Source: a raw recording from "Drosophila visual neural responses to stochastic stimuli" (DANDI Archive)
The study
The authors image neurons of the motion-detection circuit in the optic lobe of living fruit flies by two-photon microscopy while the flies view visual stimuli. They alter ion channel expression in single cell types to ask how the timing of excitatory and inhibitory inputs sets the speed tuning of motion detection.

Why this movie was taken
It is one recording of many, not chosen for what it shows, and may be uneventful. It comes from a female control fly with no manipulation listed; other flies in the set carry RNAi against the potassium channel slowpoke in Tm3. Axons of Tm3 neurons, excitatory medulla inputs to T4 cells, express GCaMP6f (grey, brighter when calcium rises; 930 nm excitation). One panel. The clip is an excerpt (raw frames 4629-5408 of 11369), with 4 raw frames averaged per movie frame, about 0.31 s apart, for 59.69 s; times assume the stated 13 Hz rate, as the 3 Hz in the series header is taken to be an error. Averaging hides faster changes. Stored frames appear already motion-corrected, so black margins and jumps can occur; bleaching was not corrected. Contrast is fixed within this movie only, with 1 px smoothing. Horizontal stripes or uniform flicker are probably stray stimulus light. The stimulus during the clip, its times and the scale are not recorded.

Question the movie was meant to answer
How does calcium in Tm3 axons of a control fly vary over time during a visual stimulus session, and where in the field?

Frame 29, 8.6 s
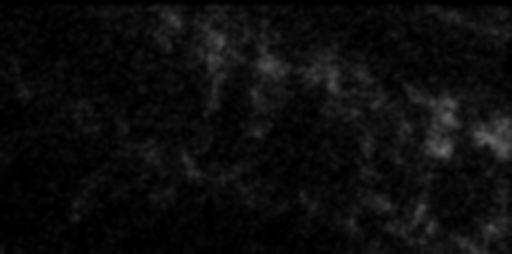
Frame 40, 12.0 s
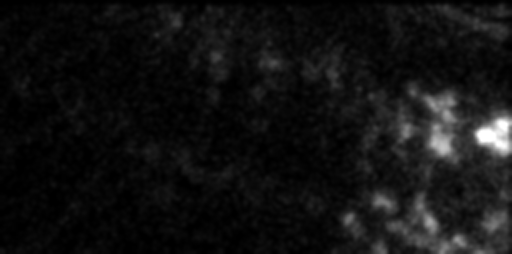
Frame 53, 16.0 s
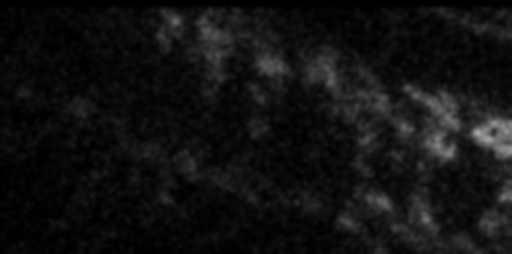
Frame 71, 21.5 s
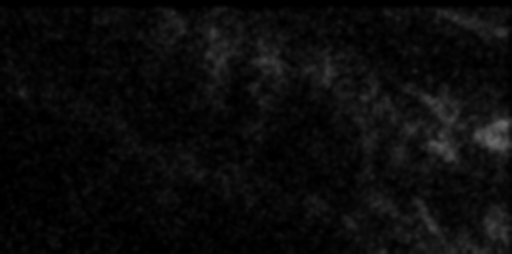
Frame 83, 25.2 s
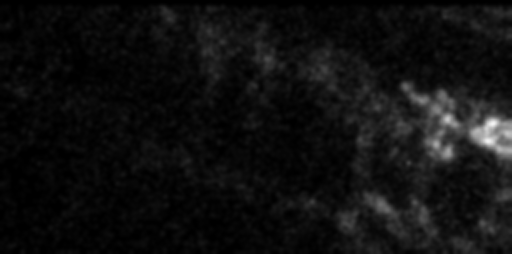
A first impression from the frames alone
Two neighbouring Tm3 groups load calcium nearly half a cycle apart, each about every ten seconds. In the frames, the end group starts to rise near 1.8, 11.4, 22.8, 32.0, 41.2 and 51.4 s. The farther group starts near 6.2, 16.0, 26.5, 36.3, 46.2 and 56.3 s. While one group is high the other is usually near rest, with a narrow border along the arc. Tm3 is known as an ON cell, so a uniform ON stimulus should drive all columns in one phase. Inference: the end columns may view a different part of the display or its edge, or they may be excited when the stimulus stops by release from surround inhibition. The stimulus record is absent, so the cause is open. Separately timed local stimulation would be an ordinary explanation.

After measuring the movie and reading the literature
Edge-of-field Tm3 columns light up between stimuli
In one control fly, most imaged Tm3 columns brighten during what appears to be a five-second flicker in every ten seconds, while the outermost arbor at one end of the field is brighter in the pause in all five complete trials; why is untested, since no stimulus log is available.

Not available: a stimulus log, a receptive-field map and the source paper. The cause below is therefore inference.

Tm3 is an ON cell, so a full-field stimulus should drive neighbouring columns together. In this fly it does not. Position-blind clustering splits the arc into two contiguous groups across both arbor layers. The far ROIs are brighter in one half of a ten-second cycle in 15 of 15 ROI-trials. The outermost arbor is brighter in the other half in 5 of 5 complete trials, by 1.5 to 2.5 times. The inner end arbor does so in 3 of 5 and the lower end part in 4 of 5, mostly because of three strong events. The reader's two antiphase groups are real, but sharp only at the tip; elsewhere there is a gradient.

The other flies supply a timetable. On absolute recording time, 3 of 3 other controls are active at about 2.2 to 7.2 s of every ten and quiet otherwise. The far group starts then in 5 of 6 cycles. The tip falls then in 6 of 6 and rises after the activity ends in 6 of 6, though two rises are small. I infer one trial of flicker then a steady pause. The reader's idea of offset excitation is supported in timing only. The 22-25 s event is a slow ramp and pause amplitudes vary, which a fixed offset response does not explain.

During flicker the end group does not simply invert. In complete, detrended cycles it follows another fly's signal with the same sign (r 0.41-0.51, 3 cycles) and the far group in the same fly (0.41-0.68, 5 cycles), inconsistently across cycles for the tip. Local scattered light may contribute, since an unstructured gap follows weakly.

The antiphase appears in 0 of 5 other flies. This suggests a feature of this fly's imaged position, not of Tm3 generally. The best account is that the end columns face the border of the display or beyond. Surround suppression with release, or a brighter border in the pause, would both fit and are not separated. Averaging and excerpting cannot put two regions in opposite phase, but five trials of one plane may be unrepresentative.

The nearest paper opened reports a few inverted Tm9 cells, attributed to receptive fields off the screen; another excluded Tm3 cells near the bezel. What is left is an ON-cell example with opposite slow level and probably same-sign fast response: a real observation, most likely an edge effect of a known kind.

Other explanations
Probabilities sum to 100; the first two are the edge account.
1. Surround suppression and release in columns outside the flickering area, about 35%. For: tip falls at onset 6 of 6, rises at offset 6 of 6, smooth gradient at one end of the arc. Against: same-sign flicker following, unless some direct or scattered light adds to it; inner end ROIs rise at only 4 of 6 offsets.
2. Mean light differs at the border, brighter in the pause, about 30%. For: sustained pause signal in an ON cell and same-sign following. Against: needs a spatially uneven display; pause amplitude varies and one event is a ramp.
3. Separate local stimulation by design, about 10%. For: would give clean antiphase. Against: 0 of 3 control flies on the same timetable show it, but they may view other positions.
4. A different or atypically tonic subset of labelled cells, about 10%. For: brighter end arbors. Against: index changes smoothly along both layers.
5. Behavioural state or spontaneous activity, about 10%. For: variable pause amplitude. Unexplained by it: clock-locked timing. Against a purely private cause: tip pause fluctuations correlate 0.46 with another fly's (n = 39), untested for significance; I cannot explain this.
6. Axial motion, tilt or stray light, about 5%. For: tract and gaps on the right brighten too. Against: conserved fine structure, no relation to shift.

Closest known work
Nearest, PMC8371135 (opened): a few Tm9 cells show a calcium decrease to full-field OFF flashes, 'likely because their receptive fields are positioned outside the boundaries of the screen'. Same: opposite-sign columns explained by screen edge. Differs: OFF cell, flashes, few cells. Left as new: a Tm3 (ON cell) example, contiguous at one end of the arc, opposite in slow level but apparently same-sign to fast flicker; one fly.
PMC8891015 (opened): Tm3 voltage correlates positively with luminance; cells with receptive fields near the screen bezel were excluded 'to guarantee full coverage of the surround'. Same cell and concern; no edge responses shown in passages read.
PMC13211874 (opened): multicolumnar C2 discussed as a source of centre-surround inhibition; no such Tm3 result in passages read.
PMC6823504 (opened): full-field binary flicker with R19F01-Gal4; no edge groups in passages read.
PMC7485980 (opened): L2 flashes; no match.

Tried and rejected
Motion or focus: rejected by shift correlations and morphology. Additive stray light: left-side backgrounds change far less than the ROIs and regressing them out leaves r about 0.5-0.64; local out-of-focus light is not fully excluded. Two independent rhythms: both phases fall on a timetable shared with other flies. Whole-response sign inversion: disfavoured by same-sign following. My earlier r = 0.55-0.65 was inflated by a shared decay in the first, incomplete cycle (0.96-0.99); complete cycles, detrended, give 0.41-0.51. Within those cycles the far group itself matches the other fly inconsistently (far_up -0.06, 0.84, -0.61), so the shared frozen sequence is suggested, best by rec_15982303 vs rec_15982510 (0.55 vs -0.09, -0.08), not proven. Slowpoke-RNAi movies have another length and phase and were not aligned.

Could processing have made it? Averaging 4 frames hides sub-0.3 s timing but cannot give opposite phases to two regions. Fixed contrast clips high peaks. Single-plane imaging leaves depth unknown. The excerpt holds only 5 complete trials of about 87 in the recording, so it may be unrepresentative. Motion correction was checked.

